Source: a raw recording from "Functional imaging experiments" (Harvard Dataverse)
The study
Two-photon imaging of one mushroom body output neuron type per fly (MBON03, MBON04 or MBON22) in 27 tethered Drosophila, each recorded in five 5-minute trials labelled alone, before, during, after-1h and after-2h. Flies were single-housed, group-housed, or single-housed and never given a second fly (inferred from file labels).

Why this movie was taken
It is epoch 3 of 5, about 14 min after epoch 1 began, from a fly of the last kind. Despite "during" in the file name, no second fly is present. The fly's first trial is its control. The adult female is head-fixed on an air-supported ball; walking is not shown and there is no timed stimulus. Neurites of MBON04 (beta'2mp-bilateral) are imaged in a single plane. Top, green: GCaMP6s (calcium). Middle: GCaMP6s dF/F, black (0 or less) to pale yellow (2.5 or more), F0 being each pixel's 20th percentile. Bottom, magenta: tdTomato, calcium-insensitive. 300 frames, 1.00 s apart, each averaging 8 raw frames; 0.311 µm/pixel. Rigidly aligned and smoothed, edges filled by reflection; focal drift, deformation and bleaching uncorrected. The authors excluded the first minute because scan onset may affect fluorescence. Not chosen for its content; may be uneventful.

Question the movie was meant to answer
Does GCaMP6s signal in MBON04 neurites change over five minutes in a fly that is alone, where and when, and does tdTomato change with it?

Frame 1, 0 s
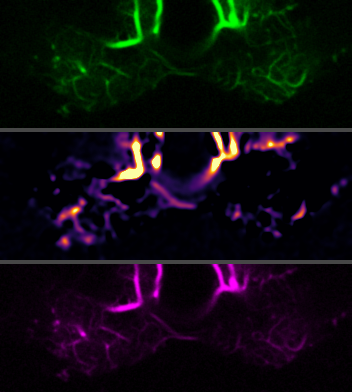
MBON04 is a mushroom body output neuron type whose dendrites collect Kenyon cell input in the beta'2 compartment of the lobes. From other work it is glutamatergic, and activating a group of output neurons that includes it drives avoidance (PMC4273436). Its dendrites are sparse, while its axon branches densely on both sides of the brain (PMC4273437) and receives synapses from other output neurons (PMC7909955). Here its neurites form thick trunks on both sides of the midline, paired arbors of fine branches, and thin processes reaching toward or across the midline. The dense paired arbors are therefore probably mainly axonal, though the plane alone does not prove it.

Spikes and synaptic input raise calcium, which brightens GCaMP6s, while tdTomato reports how much neurite lies in focus. With no other fly and no timed stimulus, the trial probes spontaneous or internally driven activity.

At the start, dF/F is at the top of its scale along much of the trunks, moderate in the midline processes and patchy in the fine branches; much of the right arbor is near its own baseline despite clear GCaMP6s. The high trunk signal could be elevated calcium, but tdTomato is also strong there, and scan onset, bleaching or a later focal shift could produce the same pattern. Whether tdTomato falls alongside GCaMP6s will help decide.

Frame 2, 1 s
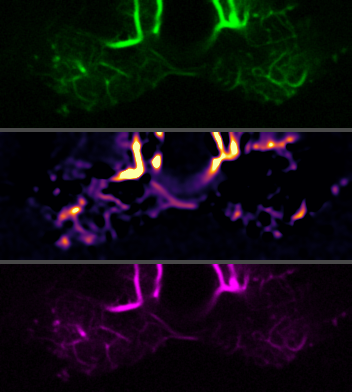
MBON04's fine arbors brighten slightly together: over this second GCaMP6s rises about 9% on both sides, while tdTomato there rises only 1 to 2%. That is about twice the usual frame-to-frame change, so a small calcium rise is possible, but this is the first second of scanning and the start of illumination could do the same. The midline processes also brighten a little, and much of that step is shared with tdTomato.

The trunks stay at the dF/F ceiling and say little about calcium. The right-hand limb running toward the midline loses about 11% in both GCaMP6s and tdTomato, so less of it lies in focus. The high starting dF/F could still reflect sustained calcium, perhaps from ongoing spiking or steady synaptic input, or neurites that lie better in focus now than they do later. One second cannot separate these.

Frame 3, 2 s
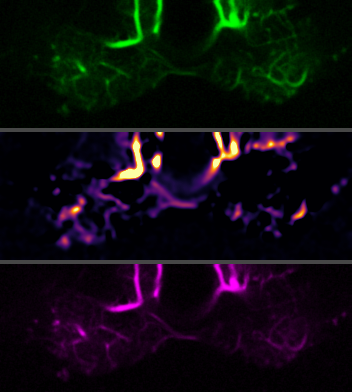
MBON04 still shows no clear new activity. The trunks stay at the dF/F ceiling, while the fine lateral branches and the midline processes dim slightly in GCaMP6s. tdTomato looks nearly unchanged, so a small fall in calcium is possible, but the dimming is close to frame-to-frame flicker and needs to continue before it counts as a decline.

The persistent pattern is more telling. Along the inner trunk of the left pair, GCaMP6s and tdTomato are bright along its visible length, yet dF/F is very high only in separate patches, with near-baseline stretches between them. A calcium rise driven by spiking would be expected to spread more evenly along a continuous neurite, although local calcium differences can occur. The patchiness therefore tilts the reading toward parts of the trunk later leaving the imaging plane, which would lower their F0 and inflate dF/F now. A matching tdTomato loss in those same patches later would support this.

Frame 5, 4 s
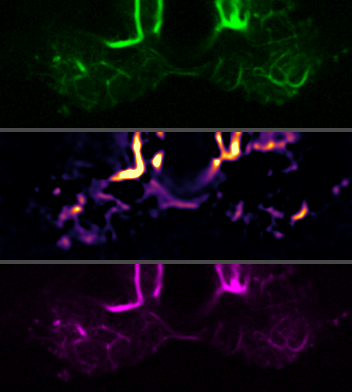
The imaging plane is moving slightly through MBON04, and no new calcium rise accompanies the shift. The limb running from the right trunk's fork toward the midline loses about a quarter of its signal in both GCaMP6s and tdTomato over two seconds, so less of it lies in focus and no calcium fall is needed. In the right arbor, thin processes near the midline become more distinct in both channels. A calcium change would not reshape the tdTomato image, so a small axial movement or deformation of the brain is the likelier cause, perhaps from the fly's own movement. The kink in the fork's upper stalks is less reliable, because reflected edge filling reaches the top few rows here.

This supports the focal explanation for part of the trunks' high dF/F. The left trunk stays at the dF/F ceiling with little change in tdTomato. In the fine arbors, GCaMP6s relative to tdTomato has slipped by about 7 to 8% on both sides since 1 s. A small, bilateral calcium decline would do this, and so could the scan-onset effect.

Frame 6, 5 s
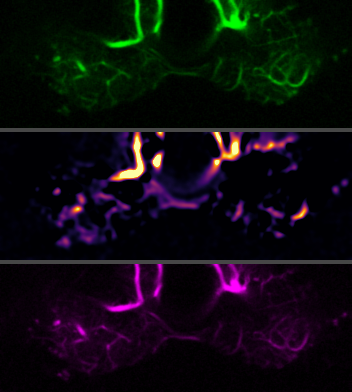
MBON04 shows no new calcium event over this second, and the slight change of focus continues. The fork's stalks regain a smooth course, as expected if reflected edge filling had kinked them a second ago. The rest of the change persists: the limb running from the fork toward the midline stays about 40% below its starting level in both GCaMP6s and tdTomato, and the right arbor's tdTomato keeps rising as more of its fine processes come into view. A matched loss in one neurite and gain in others is what a small axial shift or tilt of the brain would produce, perhaps from the fly's own movement.

The left trunks nearly hold their levels in both channels, and the arbors' GCaMP6s rises no faster than their tdTomato. The trunks' high starting dF/F is still unexplained, with sustained calcium and later focal loss both possible.

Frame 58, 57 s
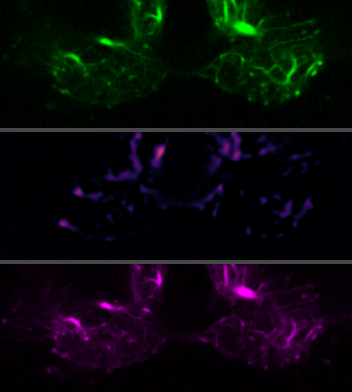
A different slice of MBON04 has come into view, and within it the fine arbors' calcium appears to drift and recover. The slice changed abruptly between 5 and 7 s: along the left trunk GCaMP6s and tdTomato both fell by about 60%, with a brief partial return at 10 s. By 57 s short segments and finer processes replace the L-shaped trunk, and the right arbor shows more branches. Growth cannot rebuild an arbor in two seconds, so the brain probably shifted or tilted axially. Because both channels fell together, the trunks' high starting dF/F was mainly focal.

The arbors behave differently. With tdTomato nearly steady, their GCaMP6s sinks on both sides by 15 to 25% from 5 s to about 32 s, recovers near 38 s and again near 50 s, then dips at 56 s. The left and right arbors largely move together, as expected if one bilateral cell or a shared input drives them. The first decline may include the scan-onset effect; the later swings look more like spontaneous calcium changes.

In the last second, dF/F rises along the old trunk and midline outlines. tdTomato rises there too, by about 20% in the trunk, so this is a slight focal return.

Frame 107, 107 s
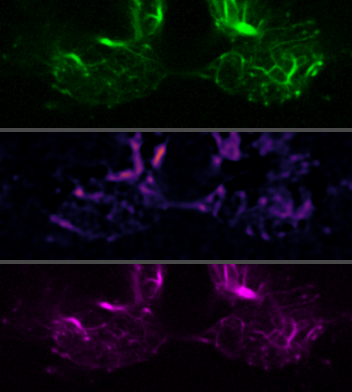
MBON04's arbors show a clear calcium rise at the end of this interval, coinciding with a brief movement of the brain. First they climb: from 57 to about 67 s GCaMP6s relative to tdTomato rises in both arbors. It then sinks slowly, interrupted by a small rise around a focal jolt near 82 s, until by 105 s it is about 20% lower on the right and 30% lower on the left than at 67 s. At 106 s the L-shaped left trunk and a curved process bridging the midline sweep into view in both channels, while many fine branches dim. Neurites cannot grow and retract this fast, so the brain probably jolted axially, perhaps as the fly moved.

By 107 s the bridge has gone, and arbor GCaMP6s stands about 24% (right) and 38% (left) above its 105 s level, with tdTomato unchanged or slightly lower. Focus cannot explain that mismatch, so spiking or synaptic input, including contacts onto the axon, probably raised calcium on both sides. In other work, walking bouts raise activity across much of the fly brain, including in glutamatergic neurons (PMC10168698), so a behavioural cause is plausible, though walking is not shown here. The faint trunk signal at 107 s is still focal.

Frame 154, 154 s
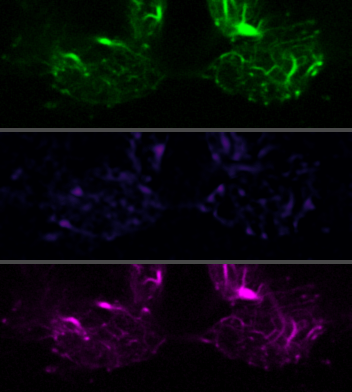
MBON04's arbor calcium stays up for several seconds after 107 s, falls, then rises again following two large movements of the brain. GCaMP6s relative to tdTomato drops back part of the way by 109 s, peaks again at 112 s in both arbors after another small jolt, and by 127 s has sunk, most strongly on the left. The 107 s rise therefore outlasted the shift that came with it, which favours calcium over focus.

At 131 s and 136 s the starting slice sweeps back for about a second each time. The L-shaped left trunk, the inner trunk and the right trunk's fork reach the top of the dF/F scale while their tdTomato rises with them, so these flares are mechanical and are the largest displacements since the opening seconds. Once the usual slice is restored, both arbors climb from their 134 s low, the left by more than a third, and peak near 147 s with tdTomato flat. By 154 s they have eased only slightly and the midline connection has faded.

Rises following jolts suggest that whatever moves the brain, perhaps the fly's own behaviour, also engages MBON04. The order could also be coincidence.

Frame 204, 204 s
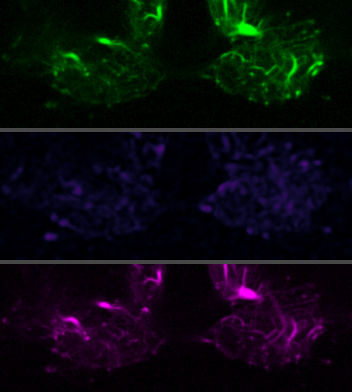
MBON04's arbors go through several modest calcium swings, while the brain settles into a different position. With tdTomato nearly steady, GCaMP6s rises in both arbors near 170 s and 188 s, falls to a low at 196 to 197 s, then climbs again, so that by 204 s it is about 20% higher relative to tdTomato on both sides than at 197 s. The 204 s frame shares almost the same plane as 154 s, and the low, even dF/F filling both arbors, including the gaps between branches, reflects this rise. Averaging over a whole arbor removes the effect of smeared branches, so spiking or synaptic input is the likelier cause. Compared with 154 s itself, the right arbor is only about 9% higher and the left almost equal.

The sharper dF/F along the right trunk's base and upper transverse branch is mechanical. From 187 s these neurites come into focus in tdTomato as well, and they stay in view for most of the remaining seconds, with a strong flare at 199 s, a weaker one at 203 s and short gaps such as 204 s. Displacement thus changes from brief excursions to a longer-held state, perhaps through a change in the fly's posture or slow drift of the preparation.

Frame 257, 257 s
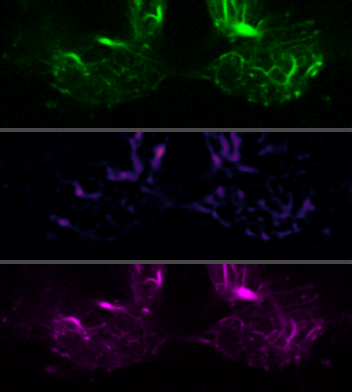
MBON04's arbors brighten and dim together several times, independently of larger shifts in the slice being imaged. GCaMP6s relative to tdTomato peaks on both sides near 223, 230 and 245 s, with lows near 213 and 226 s. The 245 s rise is the strongest: within about four seconds arbor GCaMP6s climbs roughly 10% on the right and 20% on the left while tdTomato stays level, and the diffuse dF/F spreads through the gaps between branches. Spontaneous spiking or synaptic input probably drives these swings.

From 250 to 256 s the brain is held in one position. The right trunk's base, transverse branches and diagonal process stand out in tdTomato, and high dF/F follows them with dark gaps between. This bright pattern is not rising activity: across the same seconds GCaMP6s relative to tdTomato settles downward in the arbors. At 257 s that set disappears, and a faint L-shaped left trunk, the thin midline connection and a looped branch in the right arbor replace it, with the connection and loop also clearer in tdTomato. The brain probably shifts in opposite directions, perhaps as the fly moves.

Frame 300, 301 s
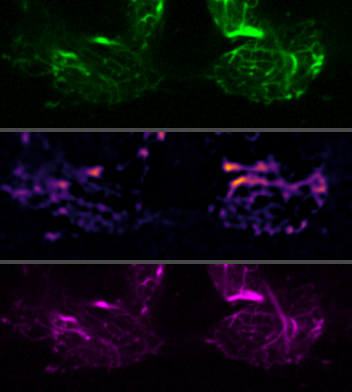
MBON04's arbor calcium rises soon after 257 s, stays fairly high, and falls in the final seconds just as dF/F looks brightest. GCaMP6s relative to tdTomato peaks near 262 s in both arbors, again near 274 s, dips briefly around 286 s and recovers by 290 to 296 s, all with little change in tdTomato. These swings resemble the earlier ones and again largely involve both sides.

The last ramp has a different cause. From 297 s dF/F climbs over about four seconds along the right trunk's base and the upper transverse branch, strongest at the base's midline-facing end. tdTomato there rises by nearly half over the same time, the diagonal process stands out, far-lateral branches of the left arbor appear in both channels, and the thin midline connection fades. The gaps between right-arbor branches darken as the branches brighten. A slow ramp could suggest building synaptic input, but GCaMP6s relative to tdTomato falls by about 5% in both arbors meanwhile. Gradual tissue displacement, perhaps from posture or abdominal movement, fits better.

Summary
MBON04 collects Kenyon cell input through sparse beta'2 dendrites and branches densely on both sides of the brain (PMC4273437), so the paired arbors here are probably mainly axon. Two things happen at once. First, movement changes which neurites are imaged. Trunk dF/F starts at the scale's ceiling and collapses between 5 and 7 s, with GCaMP6s and tdTomato falling together by about 60%, so focal loss explains it. The trunk slice returns briefly, most strongly at 131 and 136 s. From about 20 s the right trunk's base and upper transverse branch flicker on, and from 187 s they are in view most of the time; 204 and 257 s sample interruptions of that state. Second, the fine arbors show slow swings in GCaMP6s relative to tdTomato, lasting seconds to tens of seconds and closely matched left and right (correlation 0.83 after the first minute). The largest is a sag from 67 to 105 s followed by a jump within two seconds at 107 s; others peak near 147, 204, 223, 245 and 262 s. This is probably spontaneous calcium activity.

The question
Yes, GCaMP6s changes. In the trunks and transverse branches tdTomato changes with it, so those large dF/F events report focus. In the fine arbors on both sides, the midline connection and the right arbor's diagonal process, GCaMP6s also changes without tdTomato. After the first minute the arbors' ratio ranges over about 25% between its 5th and 95th percentiles, and moments sharing the same plane do not share the same ratio. Trunk ratios vary only 2 to 5%, which argues against a drift in detector gain. The fly's two earlier trials show similar bilateral swings, so they are not special to this one. What drives them is not answered: Kenyon cell input, input onto the axon and behaviour are all possible. One fly says nothing about social experience.

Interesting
First, larger brain displacements tend to be followed two to four seconds later by higher arbor GCaMP6s relative to tdTomato. The link is modest here (r about 0.3) and weaker in the two earlier trials (about 0.15), but above chance in each. Walking is known to raise activity across the fly brain (PMC10168698), so behaviour may drive both; I am fairly sure of the association and guessing its cause. Synchronised ball video with volumetric imaging would test it.

Second, the right arbor has about 1.6 times more GCaMP6s per tdTomato than the left, here and in the two earlier trials, yet its fractional swings are smaller. Higher resting calcium or unequal indicator, depth or tilt could do this. I am confident of the asymmetry and unsure of its cause; ratio imaging of the whole volume, then saturating calcium, would test it.

Third, the thick trunks barely take part in the swings, whereas the diagonal process, dim in GCaMP6s for its tdTomato, follows the arbors. Calcium entry may be concentrated in fine branches and terminals, or the trunks may belong to another labelled cell. The diagonal process probably belongs to the same active cell, or one sharing its input. I am fairly sure of the pattern; single-cell labelling would identify the neurites.

